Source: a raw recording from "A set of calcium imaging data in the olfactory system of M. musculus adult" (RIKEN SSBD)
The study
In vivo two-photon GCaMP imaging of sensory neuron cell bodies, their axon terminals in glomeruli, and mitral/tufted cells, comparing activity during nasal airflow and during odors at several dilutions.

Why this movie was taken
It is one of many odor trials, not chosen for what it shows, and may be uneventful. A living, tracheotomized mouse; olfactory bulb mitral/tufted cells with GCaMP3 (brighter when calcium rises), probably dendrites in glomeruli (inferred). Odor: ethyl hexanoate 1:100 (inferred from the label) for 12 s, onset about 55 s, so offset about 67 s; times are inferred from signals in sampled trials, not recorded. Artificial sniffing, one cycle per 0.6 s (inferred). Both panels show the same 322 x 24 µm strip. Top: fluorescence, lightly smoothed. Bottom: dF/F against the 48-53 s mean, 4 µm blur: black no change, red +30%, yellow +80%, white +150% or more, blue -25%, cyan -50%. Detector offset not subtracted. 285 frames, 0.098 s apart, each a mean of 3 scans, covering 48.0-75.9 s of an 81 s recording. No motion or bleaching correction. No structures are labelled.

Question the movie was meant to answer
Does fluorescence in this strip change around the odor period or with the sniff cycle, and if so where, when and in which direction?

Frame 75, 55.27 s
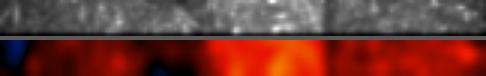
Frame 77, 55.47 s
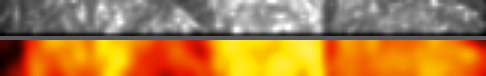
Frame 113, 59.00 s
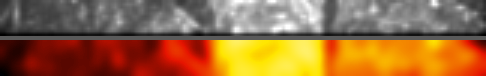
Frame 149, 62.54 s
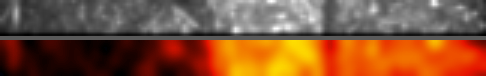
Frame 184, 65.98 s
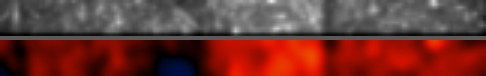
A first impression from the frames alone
The glomerulus recruited first is also the one that drops out first. Seen: at 55.27 s the middle territory leads (+35-50%) while beyond the seam is only about +10-25%. At the end, the middle territory falls smoothly from about +20% at 67.25 s to +5% at 67.55 s and is below baseline by 67.75 s. Beyond the seam holds near +22-26% to 67.45 s and is still clearly raised at 67.55 s. Inference: if one glomerulus were simply more sensitive, it should start first as odor rises and stop last as odor clears, so the sensitivity explanation in the notes does not cover both ends. Adaptation that raises the middle territory's threshold, slower input beyond the seam, or active termination in the middle territory would fit better. This is a single offset, and odor timing was not recorded.

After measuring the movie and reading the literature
One glomerulus stays active longer after odor ends
When the odor stops, one patch of the mouse smell centre falls about a third of a second later than the patch beside it in four of four repeats of one field, but the claim that the early-stopping patch was also the first to start is not supported.

In this strip of olfactory bulb, two neighbouring territories, probably two glomeruli, respond to ethyl hexanoate and follow every artificial sniff. The first reader saw the middle one (M) start first and stop first, relative to the one beyond the seam (R), and argued that this excludes a simple difference in sensitivity. The tests that would settle the cause (dilutions, an odor sensor, imaging of sensory axons) could not be run here.

The stopping half is seen in four of four trials. R reaches half-fall 0.32-0.40 s after M, and later under two other reference levels as well (0.19-0.43 s). About half a second after the last shared peak, M keeps a quarter of its elevation and R 53-68%, with a step at the seam. The difference is smallest in trial 1 one sniff later. A bright patch further left ends with M or sooner; the leftmost territory is irregular and persists in trial 2, so lateness is not unique to R.

The starting half is not supported. Both territories rise in the same sniff. Scaled to its first peak, M leads by 0.03, 0.02, 0.06 and -0.03 s, below one frame. The contrast at 55.27 s is mostly amplitude. A 0.01-0.03 s lag within odor sniffs is consistent but is not recruitment order.

Cause is untested. A slower filter from M to R, fitted up to the last odor peak, fails to predict R's late signal in trials 2 and 4, is borderline in trial 3 and is sufficient in trial 1. The airflow rhythm that R already had can account for the late bump, but not the whole excess of 0.26-0.36. M briefly loses that rhythm and drops below baseline, leaving room for earlier suppression there; R's later undershoot is deeper in four of four. I favour glomerulus-specific input, by sensitivity or slow decay, at about 55%. Since onset order is unresolved, sensitivity remains viable.

Processing could not make the difference: each frame averages three scans (0.1 s), too short for a 0.3 s gap, both territories share frames, and scaling and a trial detector offset leave fall times unchanged. The averaging does hide any onset lead. All trials are one field, so this is one biological case with inferred odor timing.

The record has no paper text and searches did not find the source. The nearest opened paper, PMC8059884, already shows glomeruli returning quickly or slowly after an odor. What is left is this one repeatable pair.

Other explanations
1. Airflow-locked (non-odor) rhythm riding on R's decay. FOR: R's pre-odor sniff rebound is 0.17-0.18 (M 0.11-0.15), and R's first post-offset rebound (0.05-0.15) is no larger. AGAINST as whole account: R's largest excess over an M-shaped fall is 0.26-0.36, more than the ~0.1 a half-cycle adds. Contributor; 15% as main cause.
2. Slower indicator or cellular decay in R. FOR: in-odor fit prefers a short extra filter (0.07-0.11 s), which suffices in trial 1 and nearly in trial 3. AGAINST: it fails in trials 2 and 4, and R loses 0.39-0.51 of its elevation in 0.29 s during odor, close to M's 0.46-0.48. 12%.
3. Active termination or earlier post-odor suppression in M. FOR: M falls smoothly (tau 0.36-0.43 s), its airflow rhythm is lost for the next sniffs (rebounds -0.06 to 0.04) and it goes below baseline. AGAINST: the patch at 96-129 um falls as early or earlier, and R's undershoot is deeper than M's in 4/4 (lowest 1 s mean R -0.23 to -0.33, M -0.15 to -0.26). 12%.
4. Adaptation raising M's threshold. R/M mean response goes 0.94 to 0.73, 1.01 to 1.01, 1.04 to 0.84, 0.99 to 1.04 over the odor, so M does not adapt more than R in 3 of 4 trials, and barely in trial 4. Threshold itself was not measured. 5%.
5. Motion or scaling artefact: unlikely, 1%.

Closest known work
Nearest, PMC8059884 (passages opened): glutamate imaging onto mitral/tufted dendrites. Same: glomeruli activated by one odorant differ in latency and duration; some return rapidly to baseline, others show 'prolonged increases that returned slowly to baseline after odorant offset'; latency differences are shared by calcium signals of the same glomeruli. Differs: reporter, 2-4 s odor, no onset-versus-offset order of neighbouring glomeruli in the passages read. Left as new: only this particular pair, and that R's later fall repeats over four trials.
PMC3610170 (passages opened): mitral/tufted GCaMP2 responses modelled as summed sniff transients, with apparent offset responses from sniff bursts. Differs: natural sniffing; here it is periodic.
PMC6597857 (abstract only): inhalation-linked dynamics under artificial inhalation; offset order not checked.
PMC6397951 (abstract only): glomerulus-specific onset latencies in juxtaglomerular cells.
PMC3578271 (abstract only): juxtaglomerular neurons coding odor offset.
PMC6768483, PMC11908152, PMC4672005 (passages opened): nothing on glomerulus-specific offset order in the passages read.

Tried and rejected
Rejected: recruited-first reading by two threshold measures (sub-frame, sign changes); airflow rhythm as full explanation (too small for the excess, though it can account for the bump); motion, saturation and detector offset as causes of the later fall. Not rejected outright: a slower filter in R (fails in trials 2 and 4, passes in 1, borderline in 3). Withdrawn from the first draft: that the raised R trough half a sniff after the last peak is evidence (M's is as high or higher in trials 1 and 3); that persistence is confined to R (left territory persists in trial 2); that R is deeper than M below baseline only in some trials (4 of 4). A single-exponential fit to R was poor (rms 0.037-0.050 v 0.015-0.019 for M) and not used. One half-rise value with a trial offset of 0.03 (trial 2, right half of R, 54.84 s) is a baseline crossing and was discarded.

